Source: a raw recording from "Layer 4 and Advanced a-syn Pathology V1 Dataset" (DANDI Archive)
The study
Alpha-synuclein preformed fibrils, which seed Lewy-like aggregates, were injected into mouse primary visual cortex (V1). Neuronal calcium was then imaged in vivo, in layer 4 at 3-6 months after injection and, in other mice, at an advanced stage of pathology.

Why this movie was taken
It is one of many recordings in the collection, and was not chosen for what it shows. It is a spontaneous activity run in V1 of live Scnn1a-Cre:GCaMP8s mouse 1303, 3 months after injection; the file does not say whether this mouse got fibrils or was a control. GCaMP8s, mainly in layer 4 excitatory neurons, brightens when they fire and does not label aggregates. Left: two-photon fluorescence, fixed contrast. Right: dF/F of the same field against each pixel's 30th percentile in this clip, black 0% to white +107%; fine speckle is noise and embossed edges are tissue motion. The clip is a 59.6 s excerpt (raw frames 1327-1926 of 3000, acquired at 10 Hz), with 4 raw frames averaged per movie frame (0.4 s), so faster events are blurred. Frames were rigidly aligned (shifts up to 8 px), downsized and smoothed. Bleaching was not corrected. Spatial scale and depth are not given; the picture may be rotated or mirrored.

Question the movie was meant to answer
What spontaneous calcium activity, if any, do the labelled neurons in this field show over the minute?

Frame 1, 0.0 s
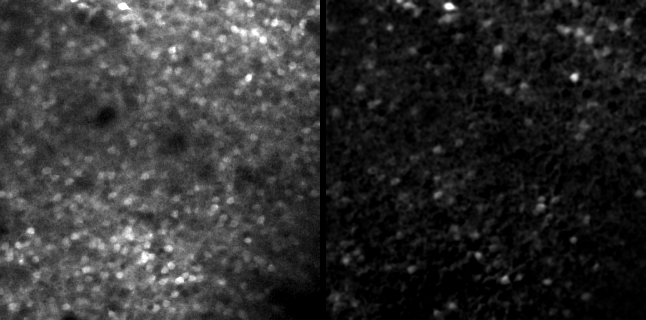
This is a sheet of V1 in a living mouse, packed with the small, round cell bodies of mainly layer 4 excitatory neurons. In other work, these cells receive visual input from the thalamus, excite one another locally and relay activity to the upper layers, while inhibitory interneurons, mostly unlabelled here, restrain them. When a neuron fires, calcium enters through voltage-gated channels and binds GCaMP8s, which brightens, then dims as pumps and buffers clear the calcium. The diffuse glow between somata is probably labelled dendrites and axons plus out-of-focus cells, and the dark, cell-free gaps are probably blood vessels. The recording asks which neurons fire spontaneously, and whether they do so alone or together. Alpha-synuclein aggregates could disturb that balance, but they are not labelled, and this mouse may be a control.

The network is now in a sparse state. Hundreds of somata are visible, yet only a couple, including one isolated cell, rise strongly above their own baseline, with a scattering of others modestly elevated. Many neurons that look bright in raw fluorescence show little dF/F, so their brightness probably reflects indicator level or resting calcium rather than current firing. One frame cannot tell whether the active cells are starting or ending a transient.

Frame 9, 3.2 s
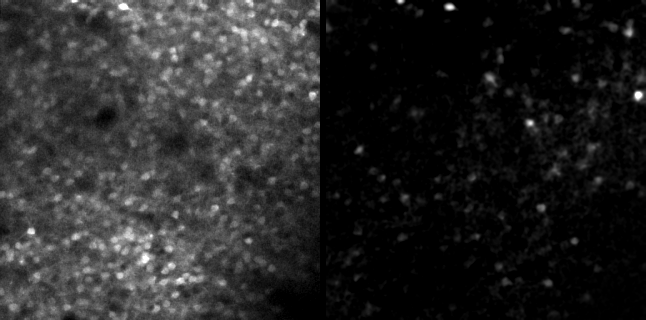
Neurons are taking turns, with individual somata firing at staggered times, while the diffuse signal around them swells and ebbs across the whole sheet. The haze rises in every part of the field by 0.8 s and is about 12% lower by 3.2 s. Somata stay fairly sharp apart from a movement near 1.6 s, so this is probably mostly calcium in dendrites, axons and out-of-focus cells; in V1, neuropil signal fluctuates coherently over at least 200 µm (PMC5519560).

The isolated active cell from the first frame fades, mostly within two seconds, so it was already at or past its peak, probably clearing calcium after a brief burst. Two other neurons, far apart, rise by 1.2 s, peak near 1.6 s and then decline, although tissue motion briefly adds false edges around that time.

Between 2.0 and 2.8 s several more switch on, and one neuron right of centre brightens sharply. Another, near the field's edge, is silent at 2.4 s and among the strongest by 3.2 s, an onset fast enough for a sudden burst. Fuzzy signal also gathers among the somata to the right, perhaps from shared input. One cell at the field's margin remains high throughout, consistent with repeated firing rather than one brief burst.

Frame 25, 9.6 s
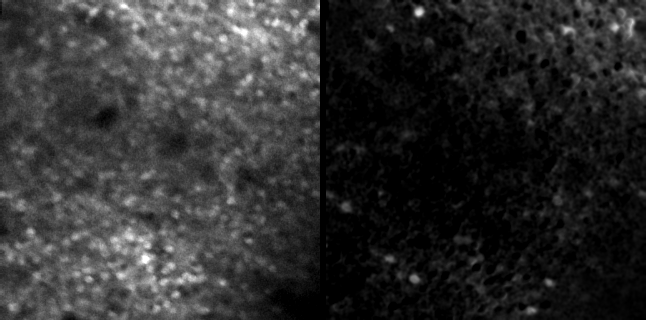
The sheet first falls quiet, then a few neurons fire in turn, and finally the tissue itself probably moves. By 4.4 s the diffuse signal is about 13% below its 3.2 s level, more so in the upper half than the lower, while somata remain sharp. Lower neuropil calcium fits this uneven fall, though an overall brightness change could share in it. The strong neuron near the edge loses about half its signal, as expected when firing stops and calcium is cleared. The long-active margin cell weakens as well. One neuron right of centre keeps most of its signal above its surroundings, so part of the general dimming is the sinking background rather than the end of firing.

At 6.4 s two widely separated neurons are bright, and both are much dimmer by 7.6 s, consistent with brief bursts. A different cell near the top margin is then strong at 7.6 and 8.4 s, and weaker by 9.6 s.

Somata first soften at 6.8-7.2 s, and at 9.6 s they blur across the sheet and soma-sized dark holes appear within a diffuse rise. Cells seldom go silent in that pattern, so the focal plane has probably shifted, perhaps because the mouse moved. This haze is therefore poor evidence of network activation, though real neuropil activity could be hidden within it.

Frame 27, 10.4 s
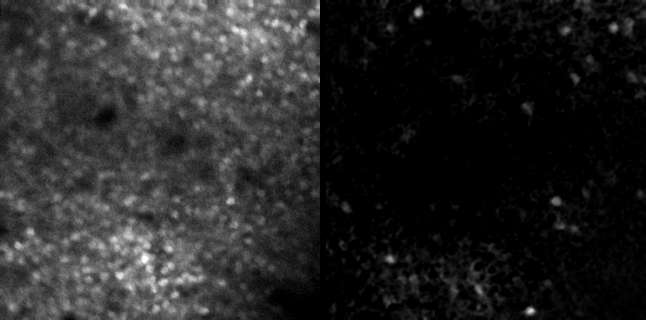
The tissue stays displaced, yet the diffuse signal ebbs and a handful of firing neurons stand out. The haze falls by about 8% within 0.8 s and most of its soma-shaped holes disappear, but somata are most blurred at 10.0 s and no sharper at 10.4 s than at 9.6 s. A return to the earlier focal plane therefore does not explain the fading haze; declining neuropil calcium is more likely, although a further small displacement could contribute. A lacy mesh outlines dark somata in the densely labelled area near the bottom margin, the residue of displaced cells, with some neuropil signal possible.

Compact somatic signals are more trustworthy. One neuron toward the lower right brightens by 10.0 s and stays high, and another at the bottom margin climbs to 10.4 s, suggesting new or continued spiking. Two other lower neurons fade, as calcium is probably cleared, while the top-margin cell remains active. Several weaker cells emerge at the upper right, but the haze may have hidden them earlier. If the mouse moved, arousal could have recruited some neurons, but behaviour is not shown.

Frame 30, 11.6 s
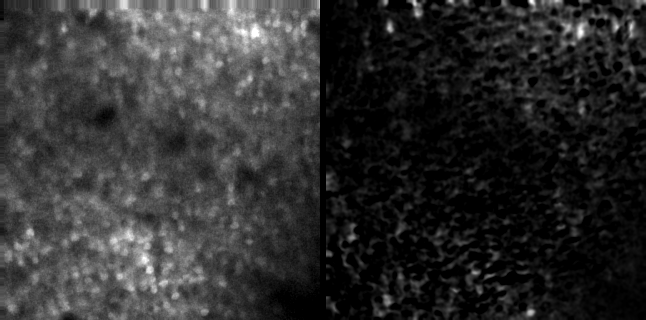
The tissue moves again, and more strongly. By 10.8 s the somata smear and thin false edges cross the field. At 11.2 s they sharpen again, but alignment has left a filled-in strip along the top margin, evidence of a real lateral displacement. At 11.6 s they blur once more, and soma-sized holes sit in a diffuse rise, strongest at the upper right. A focus shift explains this best, though arousal-related neuropil activity could add to it. The mouse may be moving, but behaviour is not shown.

Only a few cells can be read through this. An upper-right neuron appears abruptly at 11.2 s, bright in raw fluorescence and dF/F, and persists, smeared, at 11.6 s; it probably fired, but may have been carried into focus. The bottom-margin neuron stays high through 11.2 s, suggesting repeated spiking, then appears dimmer, which decay or defocus could explain.

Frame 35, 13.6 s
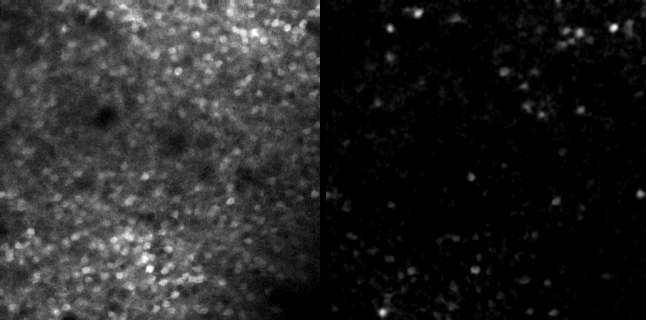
The sheet regains focus after one more blur at 12.0 s, revealing more active neurons than in the quiet spell near 4.4 s: about a dozen somata stand out strongly from their surroundings, against two to five then. Cell bodies sharpen markedly at 12.4 s and fully by 12.8 s, and most of their dark holes have filled, as expected if the tissue returned close to its plane. A weak haze at the upper right outlasts the holes and fades until 13.6 s, so some of it may be real neuropil calcium being cleared, although lingering displacement could contribute.

The upper-right neurons stay bright in the refocused plane, making genuine firing more likely there. A loose group below them is active together but not in step: one cell is strongest near 12.4-12.8 s, a neighbour near 13.2 s, and another emerges by 13.6 s. Shared input or local excitation could explain this. Arousal is possible if the mouse moved, but in darkness most excitatory neurons of V1 layers 2/3 and 4 hardly responded to running (PMC5030095). A central cell fades, while one near the lower-left margin stays high. The earlier bottom-margin neuron is dim even in focus, favouring calcium clearance.

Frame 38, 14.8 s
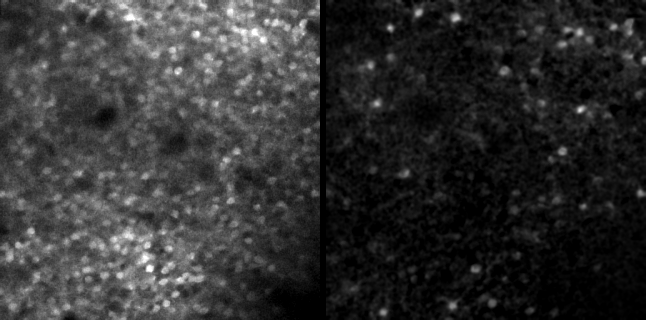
The active set is turning over again, now against a faint rise across much of the sheet. The staggered group below the upper-right cluster largely fades by 14.4 s, as does a central cell, as expected when bursts end and calcium is cleared. Meanwhile one neuron to the right of that group strengthens and another below it climbs steadily to 14.8 s. Others rise near the top and left margins, and two come up near the bottom by 14.8 s. This scattered recruitment argues against one local cluster driving the activity.

The diffuse signal builds from 14.0 s while somata stay fairly sharp, and some active cells show dim centres, as expected of an indicator largely excluded from the nucleus. Real neuropil calcium, perhaps from shared input, is therefore more plausible here than in the earlier blurs. Small soma-sized holes at the upper right still suggest a slight focus shift, so both may contribute.

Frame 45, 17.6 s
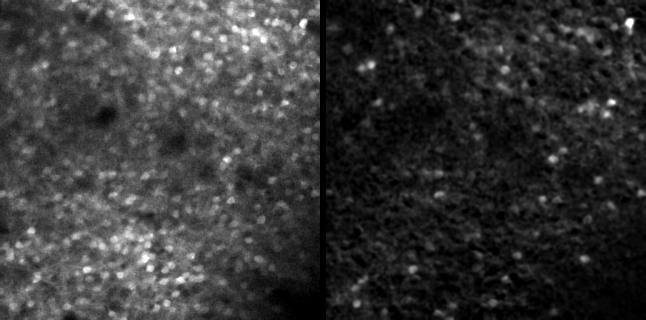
Neurons keep handing activity over to one another, with close neighbours now firing together or in sequence, while the diffuse signal swells again across the sheet. The haze peaks at 15.2 s, ebs only partly by 16.0 s, then climbs from 16.4 s to its highest level so far at 17.6 s. Embossed edges and some soma-shaped holes spread from 16.8 s, so the tissue moves slightly, but somata keep their contrast, unlike during the blurs at 9.6-12.0 s. Most of this rise is therefore probably real calcium in neuropil and out-of-focus cells.

On the right, the cell that had strengthened to 14.8 s dims while a fuzzy patch appears beside it at 15.2 s. The patch arises before the motion edges and lasts to 17.6 s, so it is probably local calcium in dendrites, axons or an out-of-focus cell. Two somata next to it are bright by 16.8 s and stay bright to 17.6 s, so they are probably spiking repeatedly; shared input or mutual excitation could link them, but so could chance.

Below, one neuron fades as its neighbour climbs, while another peaks near 15.6-16.0 s. The top-right corner cell strengthens from 16.0 s and stays high, suggesting continued spiking.

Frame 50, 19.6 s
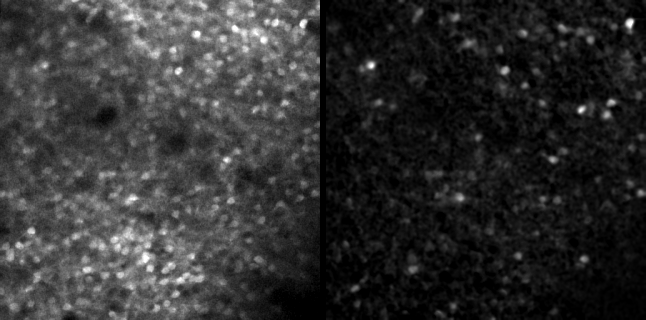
The diffuse signal recedes, leaving a small set of neurons firing in staggered fashion on a quieter background. The haze falls by about 5% from 17.6 to 18.8 s as the slight edges fade. Somata gain little sharpness over the same time, so a waning of neuropil activity explains the fall better than a return to focus.

On the right, a compact soma emerges at the edge of the fuzzy patch at 18.8 s and is strong by 19.2 s, as the patch itself fades. This neuron probably fired a burst; the patch may have included its processes or nearby neuropil. The two adjacent somata stay strongly elevated until 19.2 s and dim by 19.6 s, a long episode that suggests repeated spiking.

Elsewhere, an upper-central neuron that was already moderately active regains strength at 18.4 s, holds until 19.2 s, then declines. One of the upper-left pair strengthens as its neighbour fades, and a lower-central cell appears from 19.2 s. The top-right corner cell remains high, so brief and sustained somatic activity coexist without synchrony among cells.

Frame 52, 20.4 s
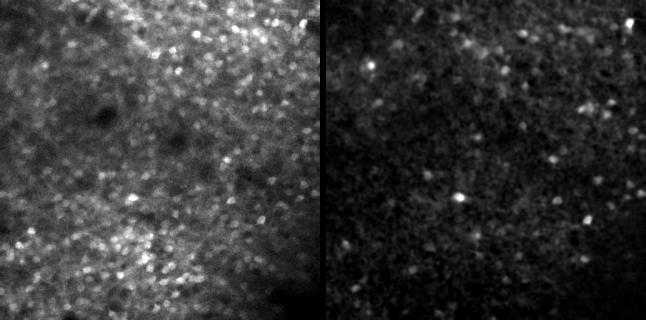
Two widely separated neurons now fire strongly while the rest of the active set turns over gradually. A lower-central cell, modestly elevated through 20.0 s, jumps by 20.4 s, and a lower-right cell that was inconspicuous at 20.0 s brightens in the same step. Both stay compact and are also bright in raw fluorescence, so each probably fired a fresh burst. Their shared timing could reflect common input or chance, and 0.4 s averaging hides their order.

On the right, the neuron that was strong from 19.2 s dims as the fuzzy patch beside it brightens again. The patch can therefore rise while that soma falls, which weakens my suggestion that it included that cell's processes; an out-of-focus neighbour or other neuropil fits better. The top-right corner and upper-left cells stay high, suggesting continued spiking.

Hazy signal also builds across the sheet, by about 5% since 19.6 s and most strongly in the upper field, reaching the level seen at 17.6 s. Somata are fully sharp this time, so a focus shift is unlikely and shared neuropil calcium is the better reading.

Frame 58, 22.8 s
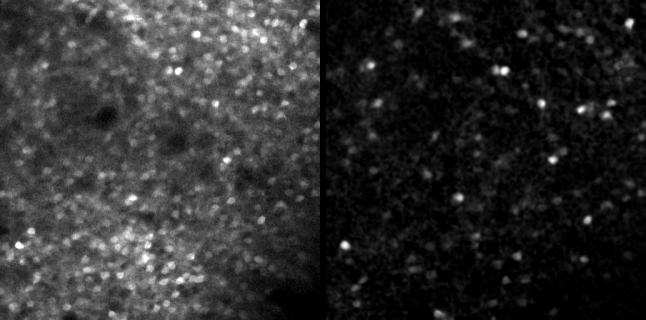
Neurons join the active set one after another, and several stay on, so more cells are now strongly active together, though not in step. A lower-left neuron climbs sharply at 20.8 s and an upper-central one by 21.2 s. Both remain high, suggesting continued spiking. The upper-central cell's immediate neighbour follows at 22.4 s and strengthens by 22.8 s, while another neuron switches on below them. This sequence could reflect local excitation or shared input with different spike thresholds, but chance is possible.

On the right, the soma beside the fuzzy patch and the two adjacent somata brighten again within the same 0.4 s, at 21.6 s, then stay elevated. This repeated co-activity makes shared drive or coupling more plausible. The patch is faint at that moment, again arguing that it belongs largely to something else.

The pair that jumped at 20.4 s dims slowly and is still well above baseline at 22.8 s. GCaMP8s usually decays faster after brief firing, so their spiking probably tapered rather than ending in one burst. At 22.8 s the diffuse signal drops by about 6% across the sheet in a single 0.4 s step. The somata stay equally sharp and the bright cells stay bright, so neuropil activity probably fell while these neurons kept firing.

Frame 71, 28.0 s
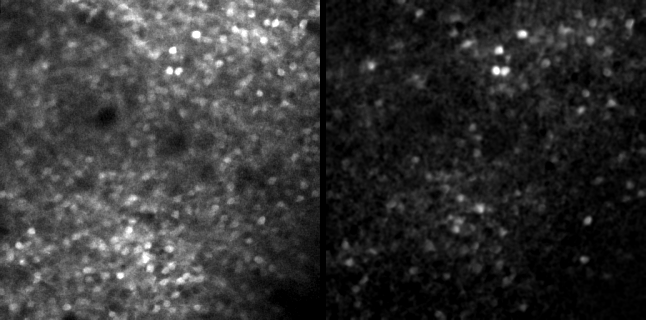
Activity contracts from a scattered set into a small upper-central cluster, whose members fire on their own schedules. Most cells bright at 22.8 s, including the lower-left neuron, fade over the next one to three seconds, as spiking tapers and calcium is cleared. The lower-right neuron that first jumped at 20.4 s is the exception: it surges again at 23.6 s and stays very bright to 26.4 s, so it probably resumed repeated spiking. A left-margin cell fires briefly at 23.6 s, and a left-central one switches on with it but stays strong until 25.6 s before decaying.

In the cluster, the right member of the close pair stays high while its partner fades by 25.6 s, when a third neuron just above is strong. A fourth, up and to the right, is very bright from 24.8 s through 28.0 s. The partner then returns brighter than before at 27.2 s, as the third dims and then partly recovers by 28.0 s. Shared input with different spike thresholds, or local excitation, could recruit them, but their shifting order argues against tight coupling.

On the right, the two adjacent somata also part ways: one nearly vanishes by 26.4 s while the other remains elevated, weakening my earlier case for coupling. A haze rises across the sheet within 0.4 s at 28.0 s while somata stay sharp, most likely a surge of neuropil calcium.

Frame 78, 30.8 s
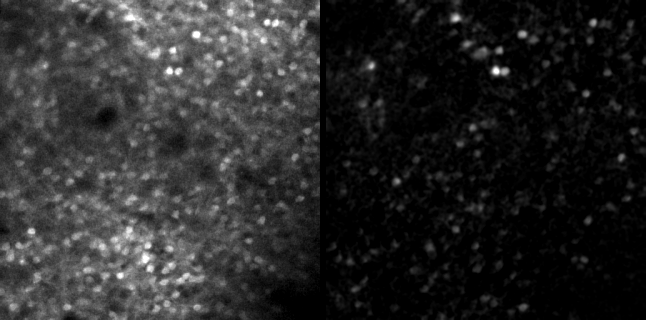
The network thins out further, to a few persistently active neurons over a quieter background. In the upper-central pair, the left neuron stays very bright throughout, probably through continued spiking, while its right partner dims by 28.8 s and then holds at a moderate level. At 25.6 s it was the right cell that outlasted the left, so this reversal again argues against tight coupling. The neuron up and to the right of them weakens only slowly. The third neuron, just above the pair, drops between 28.0 and 29.6 s, as its firing tapers and calcium is cleared.

New recruitment is sparse. A neuron near the top margin switches on by 28.8 s and stays on, and an upper-left one brightens and persists. A left-central neuron is distinct only from 30.4 s, as is a fuzzy patch beside the third neuron, perhaps dendrites or an out-of-focus cell.

The haze seen at 28.0 s fades gradually, then drops by about 6% in one 0.4 s step at 30.8 s across the field. The somata keep the same sharpness and pattern through the step, so a focus shift is unlikely; neuropil activity probably fell together over the whole sheet, though a brief brightness change could share in it.

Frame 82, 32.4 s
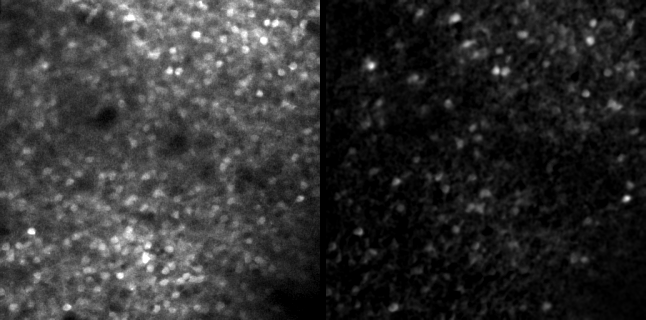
Activity shifts toward the right side of the sheet, where new neurons switch on as the upper-central pair declines. At 31.2 s two neighbouring right-margin neurons and a third below them brighten together. The lower neighbour is strongest from 31.6 s and stays high, suggesting continued spiking, while the upper one dims and the third nearly disappears by 32.4 s, as expected after a shorter burst. Shared input could start all three, but each cell's own spiking then sets how long its calcium stays up.

A separate upper-right neuron, only faint until 31.6 s, climbs through 32.4 s and also brightens in raw fluorescence, so it probably fired. Weaker signals and an irregular patch appear below it, with a haze that spreads toward the centre. Many somata stay distinct, so local neuropil calcium is plausible, though a slight focus shift could contribute.

The pair's left neuron fades toward its partner's level, so its spiking is probably tapering. The upper-left neuron remains strongly active.

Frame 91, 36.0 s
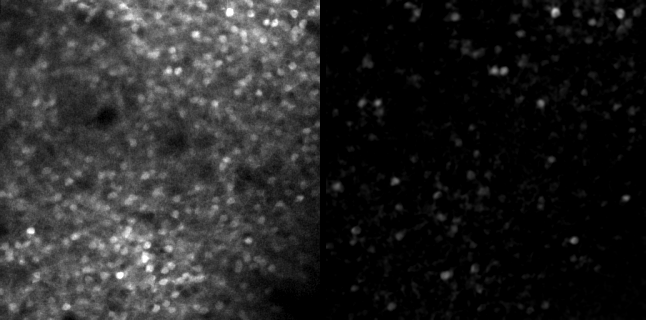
Small groups of neighbouring neurons fire in overlapping bursts, then the whole sheet dims, somata first and the diffuse signal after. In the upper-central pair, the right neuron surges by 33.2 s as the left drops. The left then rebounds by 34.8 s, though not to its strength near 28 s, so the tapering I inferred was only a pause. They share an active period but not its timing, consistent with common drive and separate spike thresholds.

Two left-side neurons rise together at 34.4 s and peak near 34.8 s, as a fuzzy patch below them strengthens. The patch is probably real local calcium in processes or out-of-focus cells. A neuron right of centre brightens alongside them, while the upper-left cell decays throughout.

At 35.2 s about half of the somata that stood out from their surroundings drop back, while the haze is still high. At 36.0 s the haze itself falls by about 9% in one 0.4 s step, in every part of the field. Somata remain just as sharp and lose little contrast, so neither defocus nor a simple brightness change accounts for this; firing probably waned first and neuropil activity then fell across the sheet. Against it, two top-margin neurons newly brighten, also in raw fluorescence, so they probably fired.

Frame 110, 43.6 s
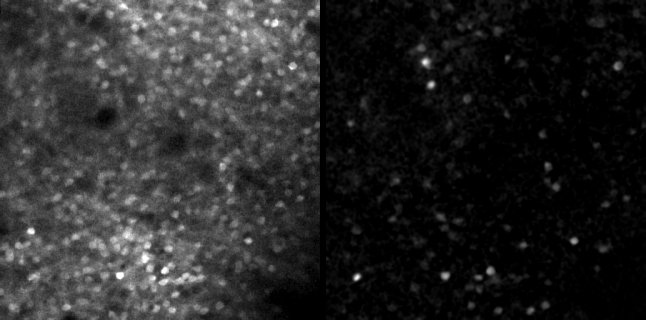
The sheet passes through its deepest quiet spell so far, then a different set of neurons takes over. A left-of-centre neuron fires at 36.4-37.2 s, the last clear burst before the pause. The upper-central pair and the two top-margin cells are weak by 37.2 s, and at 38.4 s no soma stands out strongly from its surroundings, against about fifteen at 34.8 s. The diffuse signal is then more than a fifth below its usual level in every part of the field, yet somata stay sharp and lose only about half as much contrast. Blood absorption or altered illumination would dim both alike, so they may explain part of the fall; the rest points to a shared pause in firing and neuropil calcium.

Activity returns fast and unevenly. The haze recovers by over a tenth between 38.4 and 38.8 s, dips again at 40.0 s, and by 40.4 s is clearly further recovered in the lower field than the upper, which overall illumination would not do. A lower-left neuron is strong from 39.2 s and stays high to 43.6 s, suggesting continued spiking. Two neighbouring upper-left neurons rise together from 41.2 s and are very bright by 42.4 s, consistent with shared input or local excitation. Haze spreads widely around them, probably neuropil calcium. By 43.6 s an upper-right neuron and a small right-of-centre group also emerge, so recruitment is again staggered.

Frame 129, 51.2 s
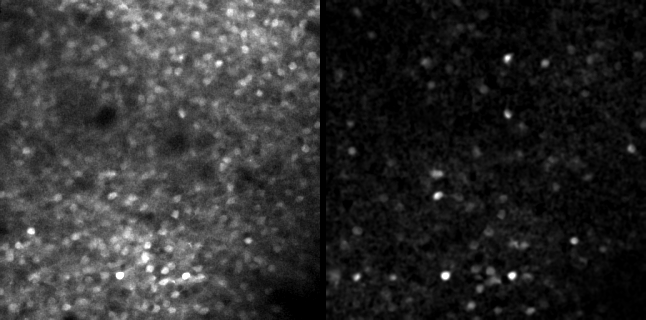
Activity shifts from the upper-left pair to the densely labelled lower part of the sheet, where neighbours first fire in turn and then briefly overlap. The pair fades over several seconds as spiking tapers and calcium is cleared. One bottom neuron peaks near 44.8 s and dims as another to its left surges by 46.0 s. That second cell is still very bright at 51.2 s, far too long for one brief burst, so it is probably spiking repeatedly. A third, to the right, rises modestly at 46.0-46.8 s, falls back by 48.0 s, then surges to full strength at 49.2 s and stays there.

That surge belongs to a wider local burst. Weak signals among the lower neurons strengthen by 48.8 s, and at 49.2 s about eleven of them stand well above their surroundings, roughly twice as many as at 47-48 s, before most subside by 51.6 s. The upper field is comparatively dark and somata stay sharp, favouring shared drive or local excitation in this region over a sheet-wide brightness change.

Recruitment then spreads: two upper-central neurons are strong by 50.0 s, and a left-central cell, active from 47.2 s, dims and rebounds at 51.2 s as its neighbour brightens, consistent with renewed common input.

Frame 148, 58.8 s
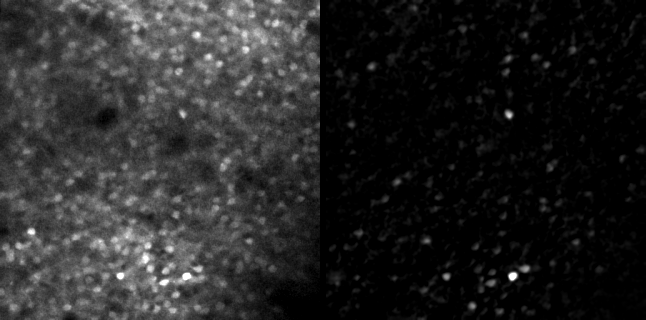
The network becomes sparse and staggered again, with a few neurons holding activity while most drop out. The left-central neighbours fade together by 53.6 s, as spiking tapers and calcium is cleared. The two bottom neurons part ways: the left one, at full strength until 54.0 s, weakens, partly recovers near 57.2 s and then declines, while the right one dips around 56.0 s, surges by 56.4 s and is still very bright at 58.8 s, consistent with renewed spiking. The upper-central pair diverges too, its lower cell dimming and recovering by 56.4 s as the upper one declines by 58.8 s. An upper-left neuron switches on by 56.4 s, is strongest at 57.6 s and then weakens.

Background dF/F falls across the field at 55.2 s, recovers, then falls again at 58.8 s with streaky edges. The first fall leaves somata as sharp as before, so lower neuropil activity or a small brightness change explains it better than defocus. At 58.8 s somata lose sharpness and contrast, so tissue displacement adds to the dimming there.

So far neighbours have often shared active periods but rarely their timing; what rises and falls across the whole sheet is the diffuse signal, not the firing of somata in step. With the treatment unknown, none of this can be tied to alpha-synuclein.

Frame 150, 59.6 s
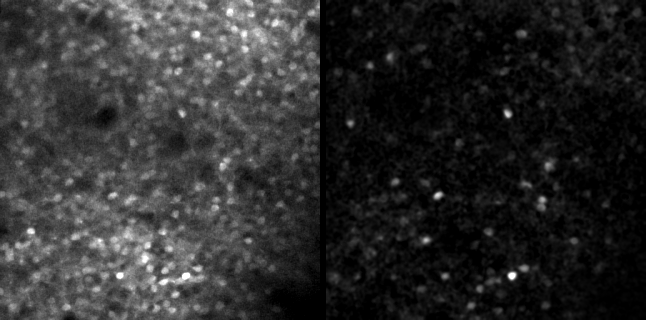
A few scattered neurons are recruited as the tissue steadies, so the clip ends in renewed turnover. The streaky edges fade and background dF/F recovers, supporting displacement as part of the preceding dimming; returning neuropil activity could also contribute.

Below and left of centre, one soma appears at 59.2 s and is stronger, and also bright in raw fluorescence, by 59.6 s, so it probably fired. Two nearby cells peak at 59.2 s and then dim slightly, which fits short bursts, though refocusing may have exaggerated their onset. A touching pair right of centre brightens together and stays up, consistent with shared input, although signal from one soma could spill into the other. Two cells on the upper left strengthen only at 59.6 s.

The bright bottom neuron and the lower cell of the upper-central pair remain active, suggesting continued spiking. Brief and sustained activity thus coexist to the end.

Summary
Spiking opens calcium channels in these mainly layer 4 excitatory neurons. GCaMP8s brightens as calcium enters and dims as pumps and buffers clear it. From other work, thalamic input and local excitation drive such cells, while inhibition restrains them.

The sheet began sparse (0.0 s), was nearly quiet around 4.4 s, then moved repeatedly, most strongly between 9.6 and 12.0 s. Once it refocused at 12.4-13.6 s, scattered upper-right neurons were active. Activity then passed from cell to cell, with two widely separated neurons jumping at 20.4 s and more joining by 22.8 s. From 25 to 36 s an upper-central pair alternated in strength. The sheet was quietest near 38.4 s, when no soma stood out strongly and the diffuse signal was over a fifth below its usual level. Upper-left neighbours took over at 41-43.6 s, then bottom neurons from 44.8 s, with a regional burst at 49.2 s and one cell still very bright at 59.6 s. Bright resting somata often showed little dF/F, so their brightness probably reflects indicator level or baseline calcium.

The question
Largely answered. The labelled neurons show two kinds of spontaneous activity. First, somatic firing is sparse and staggered: most visible somata stay near baseline at any moment, while a changing few brighten for one to several seconds. Compact somata bright in both raw fluorescence and dF/F show this best (20.4, 36.0 and 59.6 s). Neighbours sometimes share active periods, but no burst engages most somata together. Second, the diffuse signal between somata rises and falls across the whole field, often within 0.4 s (steps at 22.8, 28.0, 30.8, 36.0 and 38.8 s), while somata stay sharp. This is probably largely neuropil and out-of-focus calcium, which in V1 is coherent over at least 200 µm (PMC5519560), although brightness changes cannot be excluded as a part of it. The haze at 9.6-12.0 s is confounded by displacement; that at 16.4-17.6 s is mostly not. Spike counts, exact order and cell-by-cell rates cannot be read at 0.4 s. Any effect of alpha-synuclein is untestable here, since treatment is unknown.

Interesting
1. Some neurons stay bright for many seconds, such as the left bottom cell, which sits at the top of the display range for about 8 s (46.0-54.0 s). Repeated spiking is likely, but slow calcium clearance is possible, and altered calcium handling would matter in this model. The display ceiling could also hide separate bursts. I am confident in the long signal, less in its cause. Unaveraged traces, spike inference and simultaneous cell-attached recording could test it.

2. The upper-central pair shares active periods but swaps which cell is stronger (25.6, 28.8, 33.2 and 34.8 s). This could mean common input with separate spike thresholds. I am fairly sure of the swaps, but unsure of the mechanism, and chance remains possible. Longer recordings with shuffled controls, then paired recording or single-cell photostimulation, could separate the options.

3. The pause near 38.4 s silences somata and diffuse signal together, without blur, and recovers first in the lower field. Somatic contrast fell only about half as much as the overall signal, so uniform dimming cannot be the whole cause; I am moderately confident of a real network lull. Broad swings of the same kind occur in another run from this mouse and in two other mice, so the swings are not special to this clip. Field potential recording with a calcium-insensitive reference fluorophore, running and pupil tracking would test whether it follows brain state or blood flow.

